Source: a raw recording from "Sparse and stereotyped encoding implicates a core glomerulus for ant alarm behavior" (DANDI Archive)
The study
The authors image odour-evoked calcium signals throughout the antennal lobe, the brain's first smell centre, in living Ooceraea biroi workers. They ask how alarm pheromones are represented across its glomeruli and how alike this is between individuals.

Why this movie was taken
It is one of many recordings across ants and odours (alarm pheromones, general odorants, paraffin oil control), apparently from the unilateral alarm pheromone set. A worker 98-104 days into adulthood, expressing GCaMP6s in olfactory sensory neurons (ObirOrco-QF2, 15xQUAS-GCaMP6s, ie1-DsRed), receives 0.75% 4-methyl-3-heptanone from 2.3 to 7.3 s. The view is the right antennal lobe, up lateral and right anterior, though the picture may be rotated or mirrored. Left: GCaMP6s fluorescence in sensory axons, brighter when calcium rises; dim planes were boosted. Right: largest dF/F among planes against the first two volumes, black 0% or less to white +150%; falls are not shown, and movement or depth drift can cause speckle, patches or bright edges. Both are maximum projections of 8 of 33 planes (35-140 µm deep, 15 µm apart), so depth is lost. 40 volumes, about 1.2 s apart, 0-47.18 s; 0.385 µm per pixel. Sideways shifts were corrected per plane; bleaching was not.

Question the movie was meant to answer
Does calcium change in the antennal lobe around this odour pulse and, if so, where, when and for how long?

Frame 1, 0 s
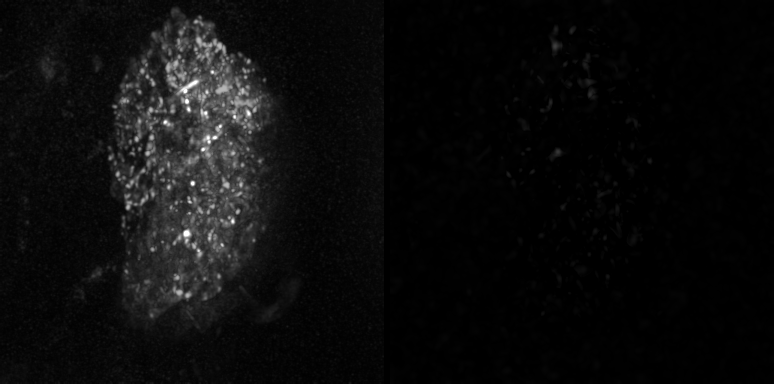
The antennal lobe is at rest, about two seconds before the odour arrives. Olfactory sensory neurons in the antenna send their axons here. In insects generally, neurons carrying the same odorant receptor converge on one or a few glomeruli, the knots of synapses where they contact projection neurons and local interneurons; this ant has about 500. An odorant opens channels formed by the receptor and its co-receptor Orco, the neurons fire, and calcium enters their terminals. GCaMP6s is driven from Orco, so this movie reports that sensory input and not the lobe's output.

The pulse of 4-methyl-3-heptanone, an alarm pheromone of this species, tests whether its input reaches a few glomeruli or many, and how long it lasts.

Sensory arbors fill the elongated lobe with resting fluorescence, densely dotted with bright puncta. These are probably axon swellings or accumulated indicator, since brightness alone does not show activity. With eight planes overlaid, individual glomeruli cannot be separated reliably. The dF/F map holds only faint, scattered flecks, with no glomerulus-sized patch standing out. This volume is itself half of the baseline, so near-zero values are expected: they set the reference and do not prove silence, and steady spontaneous firing would be invisible.

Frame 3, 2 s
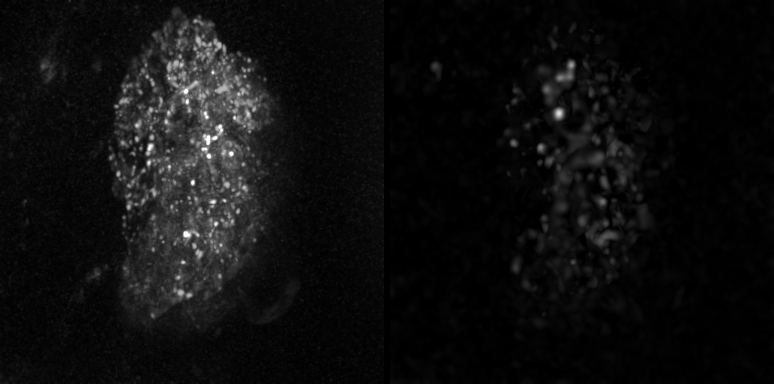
The lobe has shifted slightly from its baseline position, so the brightening at 2 s cannot yet be read as sensory input. Odour delivery is only just starting, and in this preparation calcium responses are not usually detected during the first five volumes (PMC11265976). Between about 1 and 2 s the dF/F map goes from near-empty to many small spots and a few soft patches, mostly in the middle of the lobe, with the strongest spot nearer its narrow end. Part of this jump is built in, because this is the first volume not used as baseline; other recordings, with this and a related odour, make a similar jump at the same volume.

Real movement adds to it. Calcium entry should brighten terminals in place. Instead the resting pattern itself changes: a bright rod-like process fades, different puncta come into view, and structures outside the lobe brighten too. Settling at the start of a recording, or muscle or brain movement, could do this. Responding terminals should keep brightening in the same places as the odour acts; displaced puncta should not.

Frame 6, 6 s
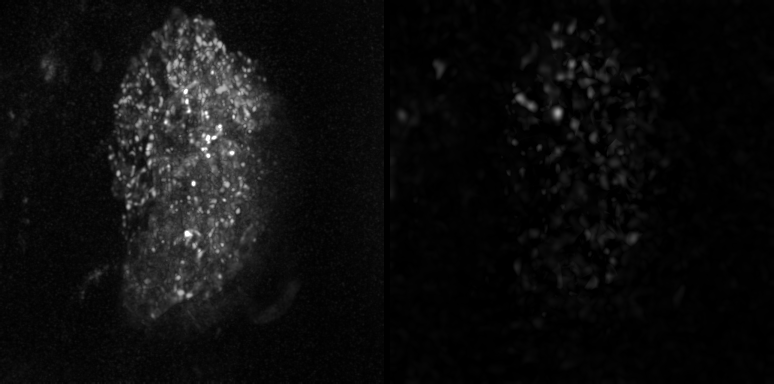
Sensory input may be just beginning at one or two small sites, although most of the lobe still shows no rise. Between 5 and 6 s a faint streak-like process on the lobe's margin, toward the wide end, starts to brighten in place, reaching about 30% above baseline, and a pair of spots appears at the opposite edge. Puncta around the streak keep their arrangement, which favours calcium entry there; the pair's surroundings have been rearranged since the baseline, so it is harder to judge. A start almost four seconds into the pulse is plausible, since responses in this preparation are not usually detected in the first five volumes (PMC11265976).

The soft mid-lobe patches behave differently. They weaken mostly between 4 and 5 s and are largely gone by 6 s while odour delivery continues, which fits the brain settling after its shift better than input. The strongest spot toward the narrow end stays put but has lost about a quarter of its signal since 2 s. It is only about 5 µm across, so a punctum brought into the imaged plane is likely. Tissue outside the lobe also brightens, suggesting that some movement continues.

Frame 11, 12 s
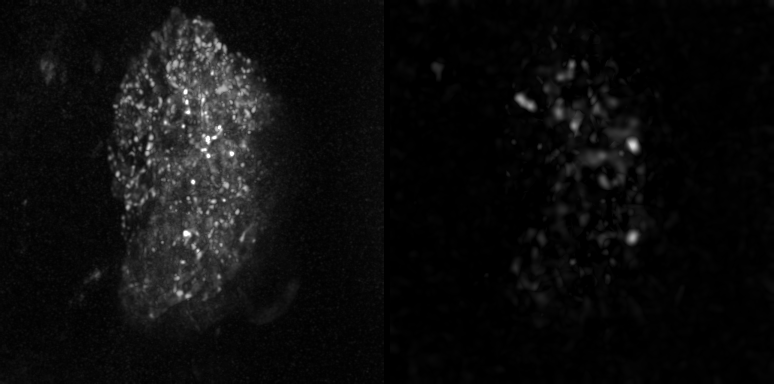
One small site on the lobe's margin now looks like sensory input driven by the odour. The streak-like process toward the wide end brightens steadily from 6 s to about 80% above baseline at 12 s, while the puncta around it hold their places, so calcium filling terminals or a thin axon bundle explains it better than tissue entering the plane. It is only about 4 µm long and probably belongs to part of a glomerulus or its incoming axons. In a second recording of this ant with the same odour the same process brightens at the same time; with 4-methyl-3-hexanol it stays flat, while that odour's own glomerulus-sized patches appear from about 7 s. Odour lag and slow GCaMP6s could carry the rise past the end of the pulse.

The pair at the opposite edge holds from 7 s. It rises at about the same time in both other recordings, including the one with the different odour, so it may be less specific input or movement tied to each trial. A nearby spot peaks at 8 s and declines. A third spot, on the streak's margin, flares only at 11-12 s and does not recur in the repeat.

A faint mid-lobe arc appears at 8 s, weakens at 10 s and broadens at 11-12 s; this waxing and waning fits depth movement.

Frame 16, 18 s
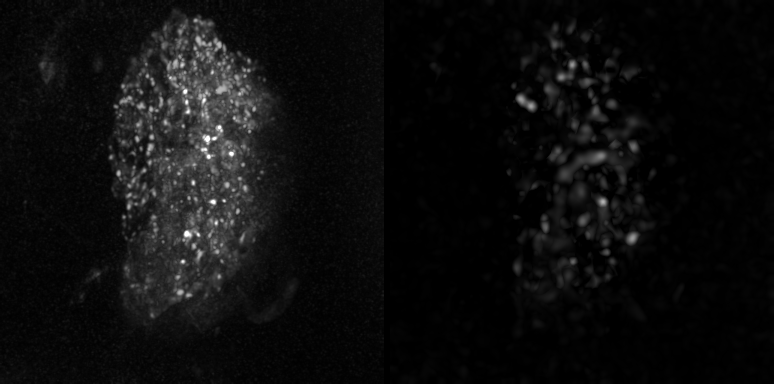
Sensory input at the marginal streak has reached a plateau, whereas the brightening in the middle of the lobe does not follow the odour. The streak stays near its peak, close to 90% above baseline, from 13 to 17 s and has begun to fall by 18 s, in the same place throughout. A smooth rise and slow decline is what a GCaMP6s response to a delayed odour pulse should look like; evoked responses in this preparation are typically measured over the 9th to 14th volumes (PMC11265976). The pair at the opposite edge declines only slightly.

The mid-lobe arc is most extended 9-11 s after the pulse ended. It nearly vanishes at 13 s, returns at 15 s, then stays broad from 16 to 18 s, about 25 µm long with its faint limbs. A dip and return within two volumes suggests tissue moving through the imaged planes. The sensory arbors support that reading there: a bright mid-lobe punctum fades from the resting image while another appears lower down and brightens in the dF/F map by 18 s, and small flecks multiply through the lobe. The spot that flared at 11-12 s fades from 16 s. Progressive depth drift probably explains most of the mid-lobe change, though slow or spontaneous calcium entry remains possible.

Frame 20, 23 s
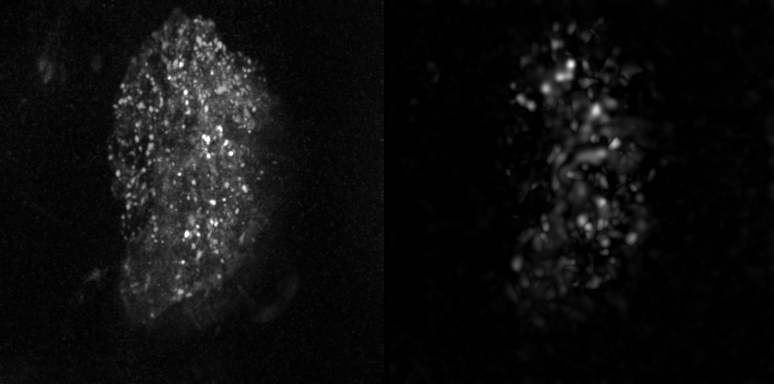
The marginal streak's calcium signal is subsiding, and sensory terminals elsewhere show no new response that can be tied to the odour, almost 16 s after the pulse ended. The streak falls gradually from 18 to 23 s without shifting, as slow clearance of calcium and GCaMP6s decay would produce, and the pair at the opposite edge dims slowly with it.

The rest of the lobe seems to be drifting further from its baseline depth. A chain of compact spots, each about 5 µm across, brightens progressively from 18 to 23 s. Slow calcium entry into a few axon swellings could brighten them, but puncta entering the imaged planes fit better, because the chain grows as the lobe's resting pattern departs from its baseline.

At 23 s another small step is likely: mid-lobe puncta are rearranged in the resting arbors, the curved structure outside the lobe changes shape, and several separate dF/F spots brighten in that single volume. The arc weakens at 21 s but recovers in the same place, so it has now lasted about 7 s. That persistence makes random flicker unlikely, without separating sustained calcium in terminals from a lasting depth offset.

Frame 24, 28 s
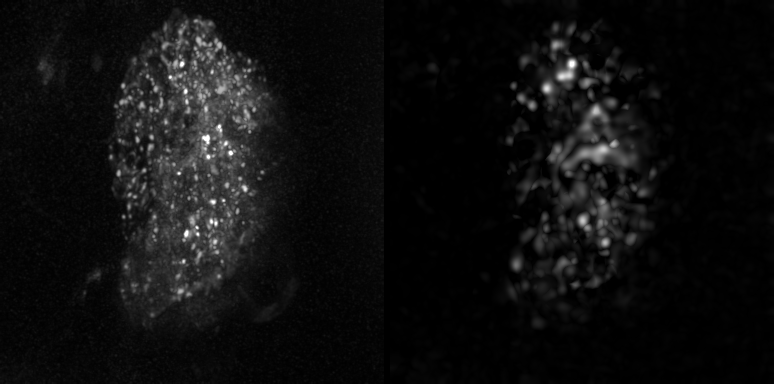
Separate parts of the lobe dim and rebrighten nearly together, which fits the whole brain moving through the imaged planes better than odour input to particular glomeruli. The mid-lobe arc, the peak beside it and several compact spots weaken by 24-25 s, begin to recover at 27 s and are bright again at 28 s, over 20 s after the pulse ended. The dF/F pattern at 28 s repeats many of the spots seen at 23 s, so part of the movement is probably back-and-forth, not steady drift alone. The sensory arbors also change at 28 s: a punctum along the lobe's wide-end margin fades and the curved structure outside looks different.

The arc, however, goes beyond its earlier state, becoming brighter and about 35 µm long, while the pair at the lobe's edge dims slightly. Slow or spontaneous calcium entry into mid-lobe terminals remains possible, but a single-volume jump accompanied by changes elsewhere cannot establish it.

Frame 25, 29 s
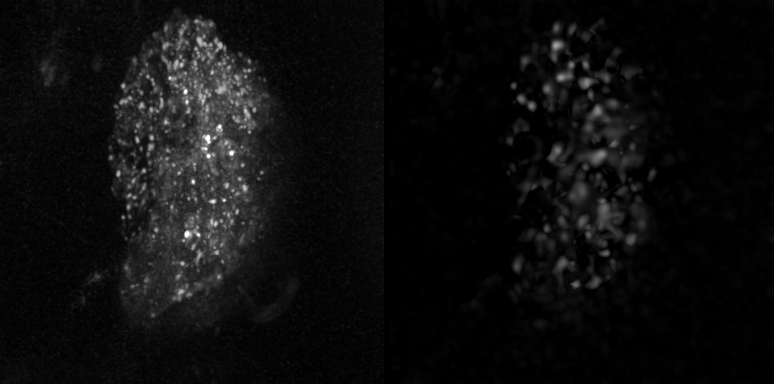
The fall in signal at 29 s looks like tissue moving back, not like sensory terminals clearing calcium. The mid-lobe arc loses its long limbs within one volume (about 1.2 s), leaving a dimmer central remnant, and most of the chain of compact spots and two bright puncta farther along the lobe dim or vanish with it. GCaMP6s might fade this much in a second after weak activity, but calcium clearance would not also rearrange the resting arbors: several mid-lobe puncta disappear, one on the lobe margin returns and the curved structure outside sharpens. The lobe's resting pattern also becomes more like its baseline as the signal falls. The arc's 28 s peak was therefore probably mostly positional.

Not everything falls equally. The pair at the lobe's edge and the marginal streak change little, continuing their slow declines. Soft patches roughly 10 µm across, between the arc and the lobe's wide end, dim only slightly and so stand out more as their surroundings darken. They are extended enough to be input to glomeruli, but they do not brighten here and come about 22 s after the pulse, so they are weak evidence for an odour response.

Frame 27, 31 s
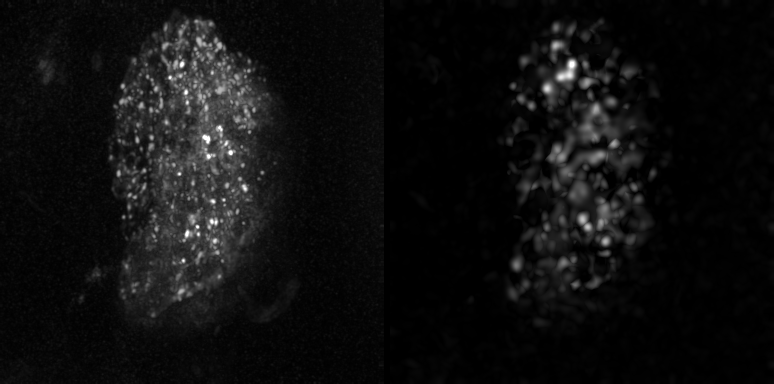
The lobe has probably swung back toward its 28 s position, so this rebrightening is better read as tissue re-entering the imaged planes than as new sensory input, now about 24 s after the pulse ended. By 30 s the chain of compact spots, the two bright puncta farther along and the limbs of the mid-lobe arc have all returned within one volume. Mid-lobe puncta that had vanished from the resting arbors reappear with them, and by 31 s the curved structure outside the lobe has changed shape again.

Calcium firing shared across many axons could make separate spots rise together, but it would not so readily restore the earlier arrangement of puncta or alter a structure outside the lobe.

The parts then diverge slightly. The chain brightens a little further at 31 s and the arc's centre holds, while its limbs fade slightly. The soft rounded patch beside the arc dims slightly at 30 s and brightens at 31 s. Structures at different depths could do this, although weak spontaneous calcium changes remain possible.

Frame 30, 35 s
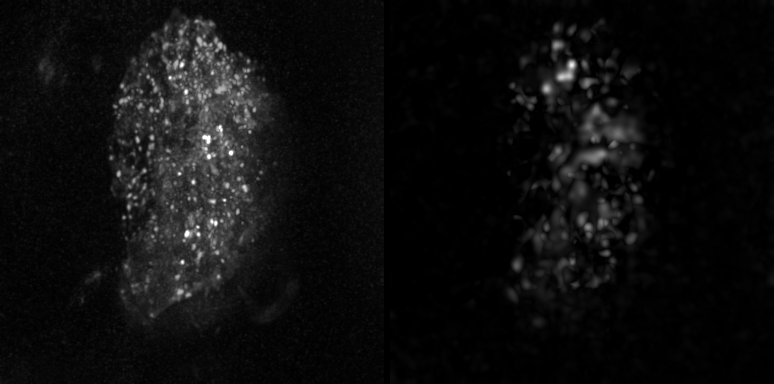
Sensory terminals beside the mid-lobe arc may have taken up calcium at 35 s, but this comes about 28 s after the pulse ended and again coincides with tissue movement. A soft patch about 20 µm across, faint and steady from 31 to 34 s, nearly doubles in the single volume at 35 s. Its breadth suits input to one or a few glomeruli better than a single displaced punctum.

Its timing is less convincing. The peak beside the arc dims at 34 s and recovers with the patch, while many small spots across the opposite half of the lobe fade at 35 s. Puncta along that margin are rearranged in the resting arbors, the process outside the lobe becomes thinner and more line-like, and the lobe's overall pattern moves back toward its baseline. Another depth step, or a tilt affecting the two sides differently, therefore probably contributes. Spontaneous firing remains possible.

The chain of compact spots stays bright, whereas the two puncta farther along dim, mostly at 34 s, and do not recover.

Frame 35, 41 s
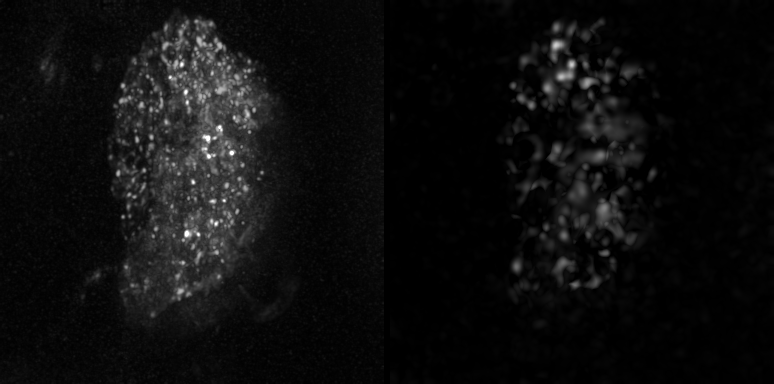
The lobe is probably rocking between positions, so the possible calcium rise in the broad patch at 35 s now looks mostly positional. The patch and the limbs of the mid-lobe arc stay clear at 36 s, dim at 38 s, return at 39 s and dim again at 40 s, with the patch partly recovering at 41 s. The chain of compact spots follows a different course: it drops at 36 s while the patch is still clear, then climbs to 40 s, when patch and arc are dim. A punctum near the lobe margin in the resting arbors also stands out at 36 and 39 s and fades between, a link that tissue motion explains more easily than firing.

On the far side of the arc from the chain, a soft patch about 10 µm across strengthens from 38 to 41 s, but this only restores the brightness it had at 31-34 s. It could be spontaneous input to a glomerulus, yet crescent- and ring-shaped outlines also multiply along the opposite margin, as displaced structures would produce. Some 34 s after the pulse, neither change points to an odour response.

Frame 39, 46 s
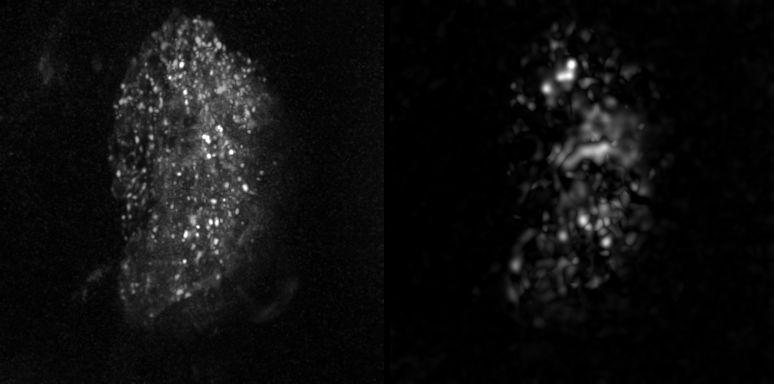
The lobe is probably still shifting between depths, and its sensory terminals show no new response tied to the odour, some 39 s after the pulse ended. The mid-lobe arc extends a lower limb at 42 s, brightens at 44 s, loses its limbs at 45 s, then becomes bright and about 25-30 µm long at 46 s. The chain of compact spots dims at 45 s and flares with it at 46 s.

Firing shared across many axons could raise both together, but at 46 s the resting arbors also change: a prominent lower punctum fades, others emerge around it and along the margin, and the curved structure outside sharpens. The dF/F pattern at 46 s also resembles the one at 28 s far more than the one a volume earlier, so the lobe has probably returned to that position. The soft patch beyond the arc dims from 42 to 45 s and brightens again with everything else at 46 s, so its rise was not an independent event. Arc and chain reappearing in the same places suggests real structures revisited, though superimposed spontaneous calcium cannot be ruled out. The marginal streak takes no part in the 46 s flare, which sets it apart from the drifting structures.

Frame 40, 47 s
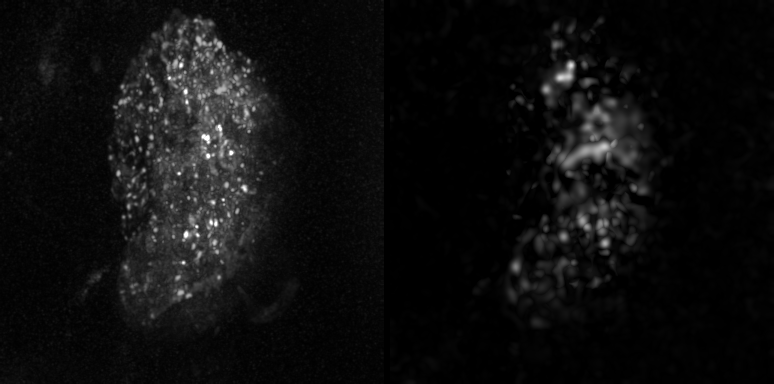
The lobe changes little in this last volume, and nothing new in it points to input driven by the odour, which ended about 40 s ago. The mid-lobe arc stays fairly bright in the same place, while the chain of compact spots and several puncta beyond the arc dim slightly. Between arc and chain, a soft ring about 10-12 µm across surrounds a dark centre. Sensory terminals around a glomerular rim could look like this, but a glomerulus sitting at a new depth would look the same.

Across the movie, the arc appeared mainly after the pulse and outlasted it, waxing and waning as the resting arbors rearranged, so depth movement probably explains most of it. The marginal streak behaved differently: it rose in place from about 6 s, peaked near 13-17 s, fell by half by about 28 s and is now weak. It is the best candidate for odour-driven input, with the pair at the opposite edge second. So little activity would not be surprising, since alarm pheromones activate few of this ant's glomeruli (PMC11265976). No whole glomerulus clearly responds in these planes, but one could lie between them.

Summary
Olfactory sensory neurons carry odour signals from the antenna into the antennal lobe, where calcium enters their terminals as they fire. GCaMP6s reports this input, not the lobe's output. At 0-1 s the lobe is at rest. At 2 s many spots and soft mid-lobe patches appear, partly because this is the first volume outside the baseline and partly because the lobe has shifted; the patches mostly fade by 6 s.

From about 6 s a small streak-like process on the lobe's margin, toward the wide end, brightens in place. It reaches close to 90% above baseline at 13-17 s and falls to half that by about 28 s, while the puncta beside it hold their arrangement during the rise. A pair of spots at the opposite edge also rises from 6 s and declines slowly.

Most other change follows movement. A mid-lobe arc, faint at 8-12 s, broadens at 16-18 s, peaks with long limbs at 28 s, collapses at 29 s, returns at 30 s and is bright again at 46 s. A chain of compact spots builds from 18 s, and a broad patch clears at 35 s, then flickers. The overall dF/F signal rises and falls as the resting pattern departs from and returns toward its baseline, so back-and-forth depth movement probably explains most of this.

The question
Probably yes, but at very few sites in these planes. The best candidate is the marginal streak, about 4 µm long: it starts almost 4 s after the odour valve opens, peaks 6-10 s after the pulse ends and decays over tens of seconds. It does not follow the drift, it brightens at the same place and time in a second recording of this ant with the same odour, and it stays flat with 4-methyl-3-hexanol. That odour evokes two clear patches from about 7 s, so a lag of this length is normal here. The streak probably is part of a glomerulus or its incoming axons. The pair is a weaker candidate, because it also rises with the other odour. The arc, patch and chain are not locked to the odour. Sparse input agrees with other work, in which alarm pheromones activated only a few of about 500 glomeruli (PMC11265976). Responses in the 25 planes not shown remain possible.

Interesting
1. The streak is too small to be a whole glomerulus. It could be an axon bundle, or the edge of a glomerulus lying between planes 15 µm apart. Confidence that it responds is moderate. Viewing all 33 planes, with paraffin oil trials and more repeats, would locate the glomerulus and test specificity.

2. The lobe rocks between depths: the dF/F pattern at 46 s closely repeats that at 28 s and differs more from the one at 45 s. Arc, patch and ring may be real glomerular rims revisited. The cause is unknown: muscle contraction, air-flow or an alarm-related motor response could each do it. A calcium-insensitive reference in sensory axons and filming the ant's body would separate these.

3. Sensory arbors carry many bright resting puncta. They could be large axon swellings, locally raised calcium, or indicator aggregates in these old workers. Their presence is clear, but their identity is not. Comparing young and old ants, with a membrane marker and electron microscopy, would test this.

